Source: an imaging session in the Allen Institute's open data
# The busiest cells in this patch of visual cortex fire between the pictures

A mouse watches familiar photographs flash on a grey screen. In one small patch of its primary visual cortex, the two most active neurons fall silent whenever a photograph appears. They start up again about a third of a second after it has gone and keep going until the next one stops them. Together they produce 59% of all the activity bursts detected in the patch during an hour of work.

Their activity on the blank screen carries information. It is three times stronger after two particular photographs than after the other six, and it all but vanishes when the mouse stops to drink. Around these two, a few other cells mark the arrival and departure of each picture, while most remain quiet.

## The circuit and the experiment

Layer 2/3 of primary visual cortex receives visual signals from layer 4 and passes them to higher visual areas. Its excitatory neurons fire sparingly and are held in check by several kinds of inhibitory neuron. One kind, the VIP cell, inhibits the somatostatin-containing inhibitory cells and can thereby release excitatory cells. This background comes from other work. No identified inhibitory cells were recorded here.

The animal was a six-month-old female whose excitatory neurons made the calcium indicator GCaMP6f. A two-photon microscope watched one plane, 175 micrometres deep, at 31 frames a second. Eight photographs, here called A to H, were shown for 250 ms each, with 500 ms gaps of grey. One picture repeated until it changed, and a prompt lick after the change earned water. Five minutes of grey came before and after the hour-long task, and ten showings of a 30-second film ended the session.

The mouse knew these pictures from 57 earlier sessions. One thing was new: for the first time, flashes were occasionally left out, 191 in all. She caught 121 of 303 changes and licked on only 1 of 45 sham changes, although she cut short 169 other trials by licking too early. She ran during 79% of the flashes, typically at 28 cm/s.

The field was dim and partly in shadow. Of 95 candidate cells, only 30 produced at least ten clear calcium transients, the brief brightenings that follow bursts of spikes. About half gave almost none and may not all be cells. Such imaging also misses most isolated spikes (Huang and colleagues, 2021, PMC8060029), so a quiet cell need not be a silent one. Ten cells followed the flashes with a highly repeatable pattern and supplied 94% of the task's 5,816 transients. Three of them supplied 77%. What follows is therefore a close portrait of a few neurons in one mouse. Ranges in brackets are 95% confidence intervals.

## 1. Three groups of cells divide up each flash cycle

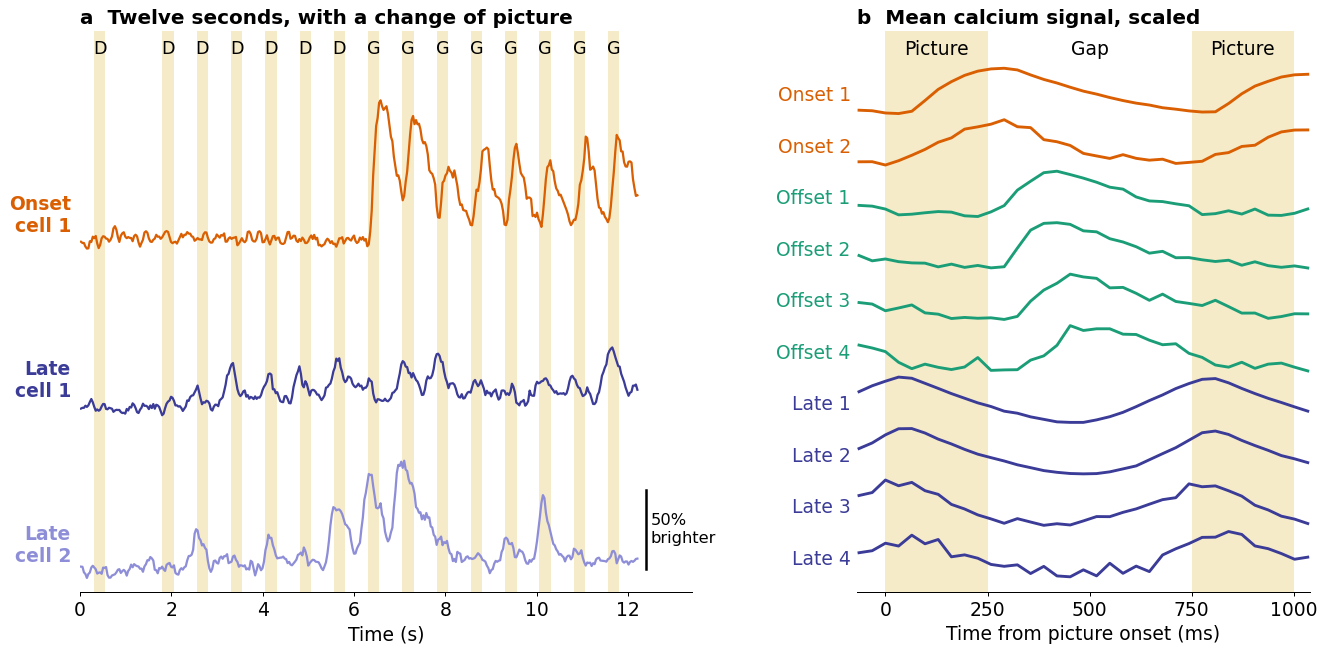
The ten task cells fall into three groups. Two onset cells respond while the picture is present, reaching half their calcium peak 123 and 133 ms after it appears. Four offset cells reach half their peak at 315 to 411 ms, which is about 65 to 160 ms into the gap. They probably respond to the picture's disappearance, although flashes of a single length cannot rule out a delayed response to its arrival. Four late cells reach half their peak at 643 to 683 ms, just before the next picture is due at 750 ms. The groups kept this order in both halves of the hour. Four of the ten signals lack a clear cell body and may come from dendrites, but each group includes at least one distinct cell body.

Eight of the ten thus do their work on a blank screen. The onset and offset cells are choosy, each responding well to only one to three pictures. A single cycle of activity in the ten cells identifies the picture 32% of the time during the flash, 27% early in the gap and 21% late in the gap, against 12.5% by chance.

The timing is trustworthy because a trace of screen light reached the detector, switching on and off within one frame of the recorded picture times. That light cannot explain responses that rise after the screen has returned to grey. Nor can the glow of surrounding tissue, whose modulation was several times smaller for most of these cells.

The sequence looks like a relay, but these cells give no sign of one. Two faint offset cells favour the same pictures as the two strongest late cells, yet a large offset response did not predict a large late response in the same gap (correlations from −0.09 to 0.00). The groups may instead have separate causes: direct visual drive for the onset cells, the reversal of local contrast as the picture vanishes for the offset cells, and slow release from inhibition for the late cells.

## 2. Pictures switch the late cells off, and an omission leaves them on

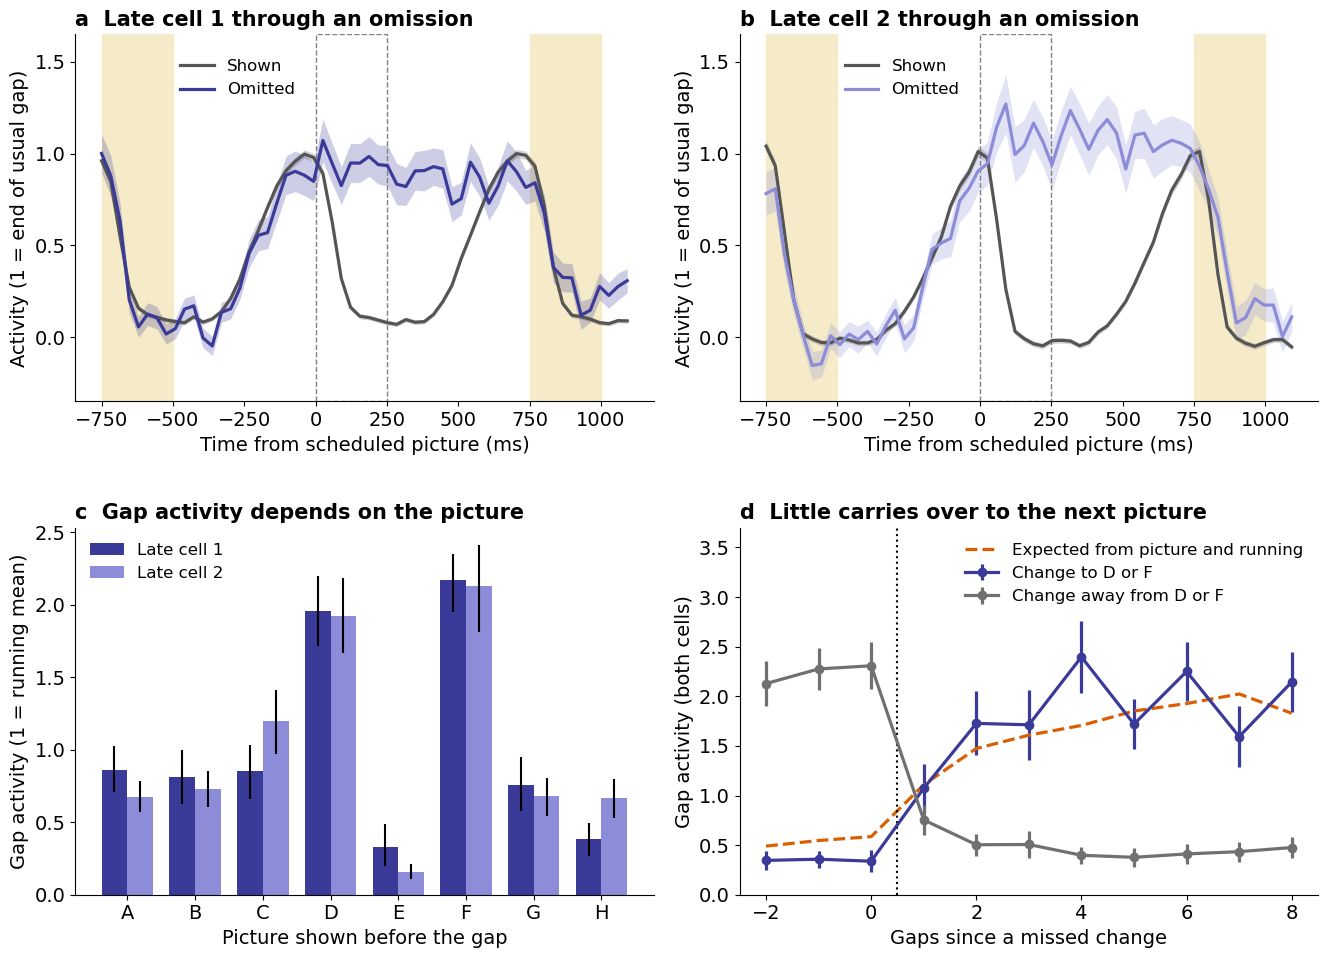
Late cells 1 and 2 are the busy pair of the opening. Once the slow decay of the calcium signal is allowed for, their activity halves about 65 ms after a picture appears. It then settles at 9% or less of its former level in one cell and at zero in the other. All eight pictures do this. The suppression is as quick as the excitation of the onset cells, which suggests inhibition recruited directly by the incoming picture.

When a flash is omitted, the pair simply carry on (panels a and b). Over the extra stretch of grey, their activity averages 0.93 (0.79–1.12) and 1.28 (0.98–1.73) times the level they had already reached when the picture was due. Neither shows a distinct burst at the moment a visual response would have begun, although cell 2 probably climbs somewhat further. The first ten omissions the mouse ever met evoked about as much activity as the session average. Only three of the 95 candidates were reliably more active during omissions than during pictures, and all three were late cells.

These cells could easily be taken for detectors of a broken expectation. The simpler reading is that the event which normally silences them failed to arrive. Both are also active on prolonged grey, when no picture is expected. That resting activity is not the whole story, however. During running, omissions in the first quarter-hour evoked 3.5 and 2.6 times the activity seen on grey before the task. Those in the last quarter-hour evoked 3.6 and 1.6 times that seen in a brief run on grey afterwards. The task therefore adds something in both cells, which could be a rebound from suppression or anticipation of the next picture.

In this same task, Garrett and colleagues (2020, PMC7043888) found that ramping between familiar pictures is common in VIP cells and rare in excitatory cells, of which 2.3% responded to omissions. The three in 95 here are of the same order, though counted differently. What this field adds is that such rare cells can dominate the detectable output of their neighbourhood. One guess is that they are the excitatory cells most strongly released when VIP cells become active.

## 3. The gap carries a fading trace of the last picture

The grey screen is always the same, but the late pair treat it differently depending on what came before (panel c). After pictures D and F they are 3.1 (2.7–3.6) and 3.4 (2.9–3.9) times as active as after the other six. Both are least active after E. The two fainter late cells favour other pictures, so D and F do not just raise activity everywhere.

Behaviour does not account for the preference. The mouse ran at similar speeds in the two cases, 32 and 30 cm/s, and the difference held at each horizontal position of the eye. In stretches of the task set aside for testing, picture identity explained 21% and 15% of the two cells' gap-to-gap variance beyond what running, pupil, gaze, reward timing and brain motion could explain. Running added 4 to 6% of its own, and pupil size added nothing.

The trace fades over about a second. Late in an omission, 0.9 to 1.25 seconds after the last picture vanished, the cells were still 1.6 and 1.7 times as active if that picture had been D or F, though in cell 1 part of this may be lingering calcium.

Little of the trace survives a new picture (panel d, with lingering calcium discounted). After 45 missed changes away from D or F, where no reward intervened, activity made 82% (64–98%) of its eventual fall in the first gap and 96% by the second. After 23 missed changes to D or F it rose more slowly, making about half of its shift in the first gap. But the mouse braked at those changes, from 24 to 14 cm/s on average, and her running predicts much the same slow rise (dashed line).

The two cells lie about 60 micrometres apart. Their gap-to-gap fluctuations remain correlated at 0.25 once picture and behaviour are accounted for, which points to shared input or a connection between them.

Very brief flashes of gratings leave a delayed, stimulus-selective depolarisation in mouse visual cortex that lasts about two seconds (Funayama and colleagues, 2015, PMC4537103). That study saw no clear late response to flashes longer than 200 ms, however, so the late cells may rely on something different. A plausible mechanism has two parts: fast inhibition common to all pictures, and a slower, picture-specific after-effect that shows only when the inhibition lifts. That after-effect could be inherited from earlier in the visual pathway, like an afterimage. Nothing here shows that the mouse uses it as a memory.

## 4. Stopping turns the circuit down, and the late cells are slow to return

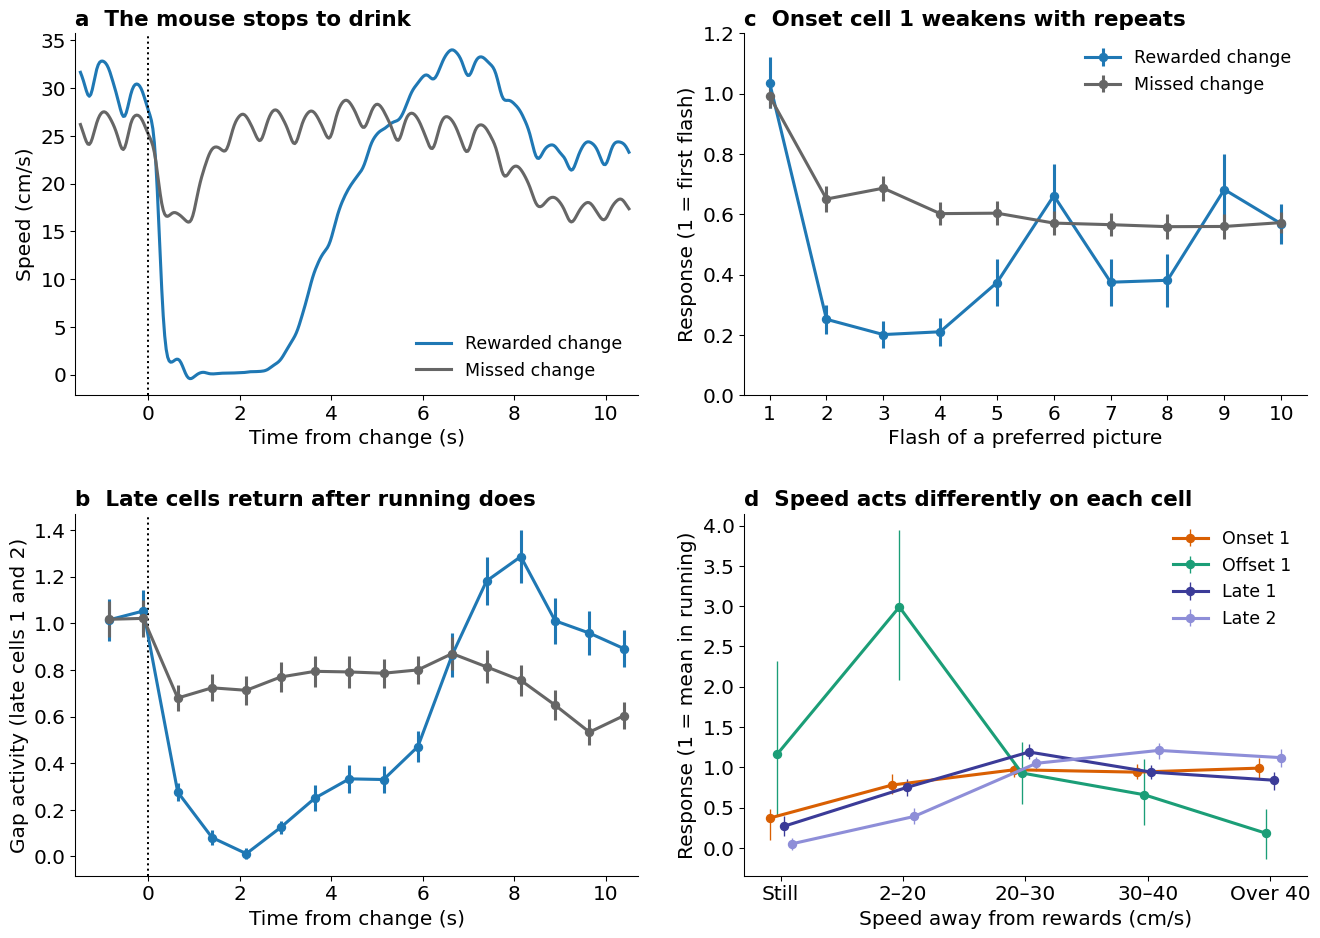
After a rewarded change the mouse stands still for about three seconds to drink (panel a). All ten task cells then fall to less than half of their response during running, though the faint ones are measured imprecisely. The strongest onset cell keeps 33%, while the late pair keep only 6% and 2%. Much of this goes with stopping itself: during pauses without licking or reward, the same three cells keep 37%, 27% and 5%. The onset cell's resting brightness was unchanged during drinking, which argues against the tissue having moved out of focus.

The late cells do not track speed from moment to moment (panel b). Running is halfway restored 3.8 seconds after the change, but the late pair take about 6 seconds. At a matched speed of around 25 cm/s, they give only 30% and 16% of their usual activity in the first seconds after the drink. A slowly recovering brain state, perhaps set by acetylcholine or noradrenaline, would fit. Recovery after unrewarded stops was also gradual but quicker, so drinking may add to the delay.

Individual cells depend on speed in different ways (panel d). Onset cell 1 and late cell 2 strengthen and then level off above about 20 cm/s. Late cell 1 peaks at 20 to 30 cm/s. Offset cell 1 gives two to three times its average response at 2 to 20 cm/s and a fifth of it above 40 cm/s. It seems to favour setting off: at those low speeds it gave 3.7 times its average when the mouse was accelerating and 0.8 times when she was braking. Context matters as well. On prolonged grey after the task, late cell 1 was nearly as active at rest as during running, whereas late cell 2 lost most of its activity.

Locomotion is known to enhance visual responses in ways that depend on cell type and visual context (Pakan and colleagues, 2016, PMC5030095). No single gain factor describes even these four neighbours.

## 5. Repetition weakens the onset cells, but not detectably the gap cells

Onset cell 1 responds most to the first flash of a preferred picture (panel c). After missed changes, its response falls to 66% on the second flash and settles at 57% (52–62%). It settles at the same level when the mouse keeps running throughout. A single omitted flash restores much of the loss: the next response is 1.5 times the adapted level, compared with 1.7 times for a real change. The fainter onset cell also responds about twice as strongly to the first flash as to later ones.

After rewarded changes, the response of onset cell 1 drops much further, to about 20% on the second to fourth flashes, and then recovers although the picture is still repeating. Half or more of that apparent adaptation comes with the mouse stopping to drink.

None of the eight offset and late cells reliably favoured the first flash, though the faint ones could hide an effect. One offset cell did the reverse, giving only 40% of its later response to the first flash. Quick loss and quick recovery in the onset cells fit short-term depression of their input synapses, a mechanism proposed to support change detection in this task (Hu and colleagues, 2021, PMC8480767).

There was little sign of fatigue over the hour. During running, onset cell 1 gave 1.07 (0.92–1.27) times as large a response in the last twenty minutes as in the first, while the mouse's hit rate fell from 53% to 29%. The late pair grew by about 45%, and the faint onset cell grew too. That growth cannot safely be called plasticity, because the pupil widened, the tissue slid about 16 micrometres and the late pair's resting brightness rose by 40 to 65%.

## 6. The clearest visual response persists when the mouse misses a change

The mouse's success depended heavily on the incoming picture. She caught 55% of changes to five of the pictures, but only 15% of changes to B, E and G. Yet B and G are exactly the pictures that drive onset cell 1. It produced a clear transient on every one of the 64 changes to them that she missed, as it did, more weakly, on about 90% of their repeats. Its response on those misses was within 10% of its response on the 13 hits, a difference within chance.

Her legs suggest that there were two kinds of miss. When she was running and let a change to an easy picture pass without licking, she still halved her speed on 22 of 35 occasions. For the three hard pictures she did so on 8 of 82, not far above the 3% seen on ordinary repeats. Many easy changes were apparently noticed but not answered, while hard changes seldom disturbed her at all.

A strong, dependable response in a primary visual neuron therefore does not ensure a behavioural one. The decision presumably rests on a much larger population, in which these pictures may stand out less.

## 7. A film brings out a different set of cells

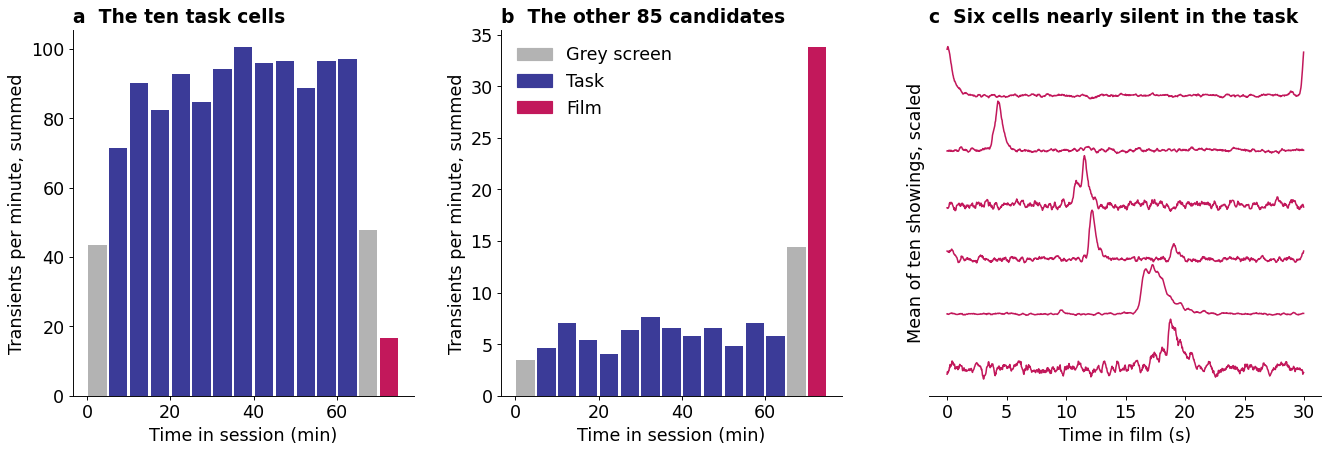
The quiet majority includes healthy visual neurons. When the film began, the summed rate of the ten task cells fell from 91 to 17 transients a minute. Late cell 1 dropped from 32 to fewer than 2, as expected of a cell that is suppressed by pictures and now gets no gaps. Meanwhile the other 85 candidates rose from 6 to 34 transients a minute. The rise remained when only periods of running, or of similar pupil size, were compared.

Six cells that together gave 6 transients in the whole task hour gave 78 in five minutes of film, each at its own repeatable moment. The change was abrupt, which argues against a slow drift into focus.

Choosing cells by their task activity exaggerates this contrast somewhat, and the film offers motion and far more variety than eight stills. Familiar pictures are known to evoke less excitatory activity than new ones (Garrett and colleagues, 2020), but this session cannot separate familiarity from narrow tuning. It does show that the sparseness of this patch depends on what is on the screen.

## What the patch appears to do

With well-learned pictures, a very small set of excitatory cells carries the detectable output of this patch. Onset cells report which picture has arrived and whether it is fresh. Offset cells report which one has just left. Late cells fill the rest of the gap with a signal shaped mainly by the last picture and by whether the animal has been on the move.

The timings and sizes are measurements from this one session. The inhibition, synaptic depression and slow modulation offered to explain them are hypotheses. Varying the length of the gap would test the central one: cells released from inhibition should restart at a fixed delay after each picture, whereas cells that anticipate the next picture should learn to shift with its schedule.

